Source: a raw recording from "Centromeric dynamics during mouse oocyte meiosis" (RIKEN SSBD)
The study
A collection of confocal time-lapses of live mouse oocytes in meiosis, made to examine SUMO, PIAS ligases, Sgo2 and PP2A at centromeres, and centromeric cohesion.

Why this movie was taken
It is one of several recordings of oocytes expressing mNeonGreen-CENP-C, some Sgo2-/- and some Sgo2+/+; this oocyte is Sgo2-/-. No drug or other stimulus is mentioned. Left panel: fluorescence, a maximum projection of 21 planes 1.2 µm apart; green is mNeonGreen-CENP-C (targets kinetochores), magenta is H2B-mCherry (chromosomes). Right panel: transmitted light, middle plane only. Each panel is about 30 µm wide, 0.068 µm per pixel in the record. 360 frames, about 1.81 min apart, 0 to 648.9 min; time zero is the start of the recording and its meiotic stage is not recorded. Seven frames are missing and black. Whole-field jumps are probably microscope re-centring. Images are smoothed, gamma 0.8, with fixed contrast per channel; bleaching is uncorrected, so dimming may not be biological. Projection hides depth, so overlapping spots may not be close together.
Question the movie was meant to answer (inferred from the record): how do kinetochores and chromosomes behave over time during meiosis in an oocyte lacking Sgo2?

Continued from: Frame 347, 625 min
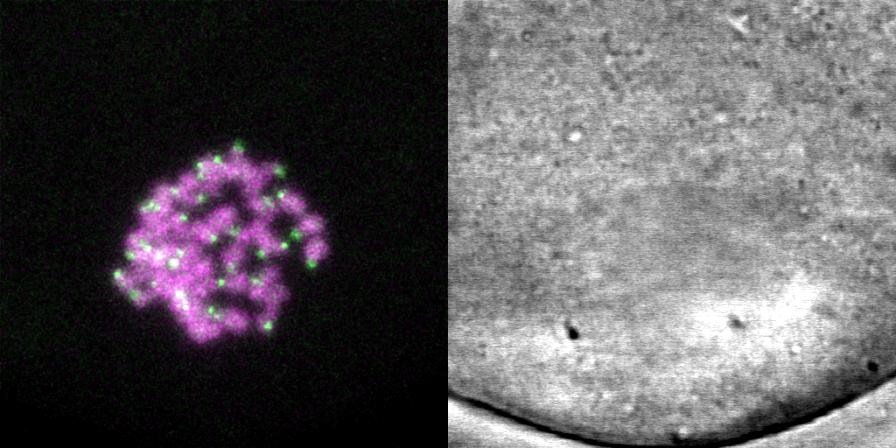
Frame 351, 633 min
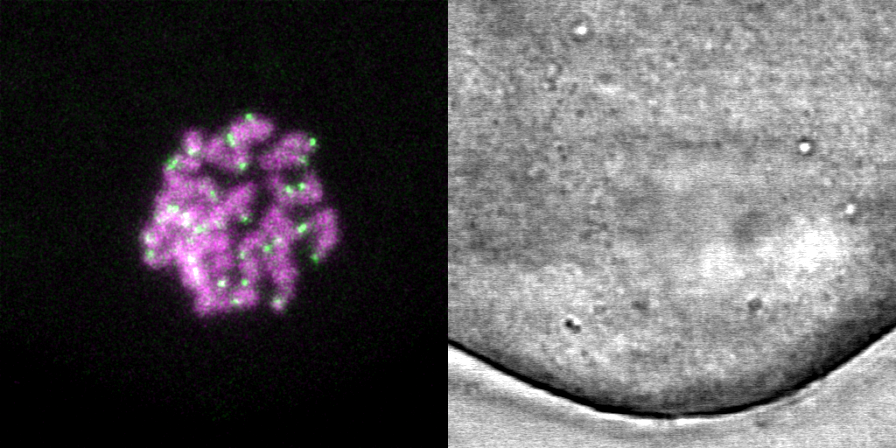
The outer chromosome set keeps rearranging while condensed, suiting a prometaphase II-like state: no nucleus re-forms and no plate appears. Chromosomes turn individually, probably as microtubules capture and release single kinetochores. An upper-rim chromosome swings outward with its mNeonGreen-CENP-C focus leading by 629 min, then folds back, and a small group protruding from the opposite rim at 627 min draws in. Mostly after 629 min, gaps open along the upper rim, resolving short, separate H2B bodies, though the set's width falls slightly to about 13 µm.

Roughly 35–40 clear CENP-C foci can be distinguished. If homologues segregated evenly, 20 chromosomes would be here, so most sister kinetochores must be resolved. The foci also lie farther apart than in a Sgo2+/+ oocyte after anaphase I, typically about 0.9 µm from the nearest neighbour against about 0.6 µm there, where most foci sit as pairs on dyads; most sisters here are therefore probably separated. One pair stays within about 1 µm throughout and nearly merges by 633 min; these could be associated sisters or chance neighbours, so universal cohesion loss remains unproven.

The set stays about 6 µm from a smooth cortex, and the indentation does not return. That cortex curves with a radius of about 21–23 µm, tighter than the roughly 30–40 µm of the oocyte cortex early on but broader than a typical polar body. It may be an off-equator section of the oocyte or an unusually large protrusion, so neither furrow regression nor polar body formation is established.

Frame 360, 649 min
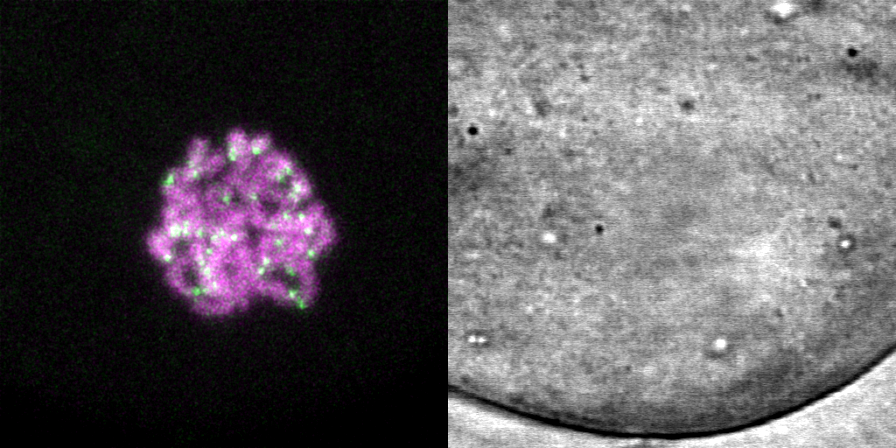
The outer chromosome set stays condensed and ends the recording in a prometaphase II-like state: no nucleus has re-formed and no metaphase II plate has assembled.

Kinetochores still appear to be recaptured individually. Through about 640 min, a slender rod at the rim nearest the cortex reaches outward with its mNeonGreen-CENP-C focus leading. A second focus-tipped rod appears beside it by 643 min. Their foci then draw from roughly 1.7 to 1 µm apart while a gap stays open between their bodies. Probably both kinetochores are being drawn to the same microtubule bundle or minor pole, though tilt could contribute. Such convergence shows that close foci need not mean intact sister cohesion. Clear foci still number roughly 35–40, about twice the 20 chromosomes expected, so most sister kinetochores are resolved, and their spacing stays wider than on Sgo2+/+ dyads. Complete separation without Sgo2 remains unproven.

Mostly after 640 min, rim gaps close and the set becomes slightly smaller, through gathering or tilt. The nearby cortex stays smooth, leaving polar body formation unresolved.

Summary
A mouse oocyte in meiosis I segregates 20 bivalents, whose homologues are held by crossovers and arm cohesion while microtubules pull their kinetochores toward opposite poles. In other work, Sgo2-PP2A protects centromeric Rec8 when separase cleaves arm Rec8.

Here, bivalents were already largely bioriented at 0 min. At 69 min an almost end-on plate resolved 20 H2B bodies, most with two mNeonGreen-CENP-C foci. The spindle turned repeatedly, and from about 217 min side-on views showed foci on both faces of the plate. Single bivalents were displaced toward either pole, and at least one drew back. Homologues stayed joined until about 568 min, with about 40 clear foci, then parted abruptly between 571 and 578 min, probably through separase activation, as the foci nearly doubled toward 80. Slower chromosomes cleared the interzone by 586 min. The cortex beside the outer set bulged and indented, but the indentation was gone by 622 min. That set stayed condensed and rearranged without forming a nucleus or a metaphase II plate by 649 min.

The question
The movie answers this largely. Without Sgo2, bivalents stayed intact and bioriented (69, 217, 394 min), and homologues separated at 571–586 min, so Sgo2 was not essential here for holding or releasing homologues.

Sister centromeres probably separated too early. Foci nearly doubled at anaphase I and their typical spacing grew from about 0.6 to 1 µm by 577 min; the outer set kept roughly 35–40 foci about 0.9 µm from their nearest neighbours until 649 min. In the one Sgo2+/+ oocyte seen through anaphase I, sister foci also resolved but stayed about 0.6 µm apart, mostly as pairs on dyads. This matches the single chromatids reported after meiosis I without Sgo2 (PMC3816256). Limits remain: projection prevented tracking individual sisters, the retained set left view, and few oocytes were compared.

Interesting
1. The spindle turned repeatedly for hours before anaphase, sometimes more than nearby organelles did. Sgo2+/+ spindles of the same dataset also reorient, so this is probably not caused by loss of Sgo2; weak cortical anchoring or actin-driven forces could explain it. I am fairly confident of the rotation, less so that it is independent of oocyte rolling. Labelling microtubules, actin and the cortex in both genotypes would test it.

2. Cytokinesis is unresolved and may have failed. The final cortex near the tracked set curves with a radius of about 25 µm, between the early oocyte cortex (roughly 30–40 µm) and the polar body of a Sgo2+/+ oocyte (roughly 10–12 µm). It could be a regressed furrow, an off-equator section or an unusually large polar body. In other work, only 61% of Sgo2-deficient oocytes extruded a polar body, against 88% of controls (PMC3816256). Confidence is low; whole-oocyte 3D imaging with membrane and myosin markers would decide.

3. Sisters appeared to part within about 6 min of homologue release, not before it. In metaphase I, close CENP-C doublets were about as frequent as in three Sgo2+/+ oocytes, so many were probably overlaps. This suggests that centromeric cohesion held until separase acted. Confidence is moderate; a separase sensor with 3D tracking of sister kinetochores in both genotypes would test it.

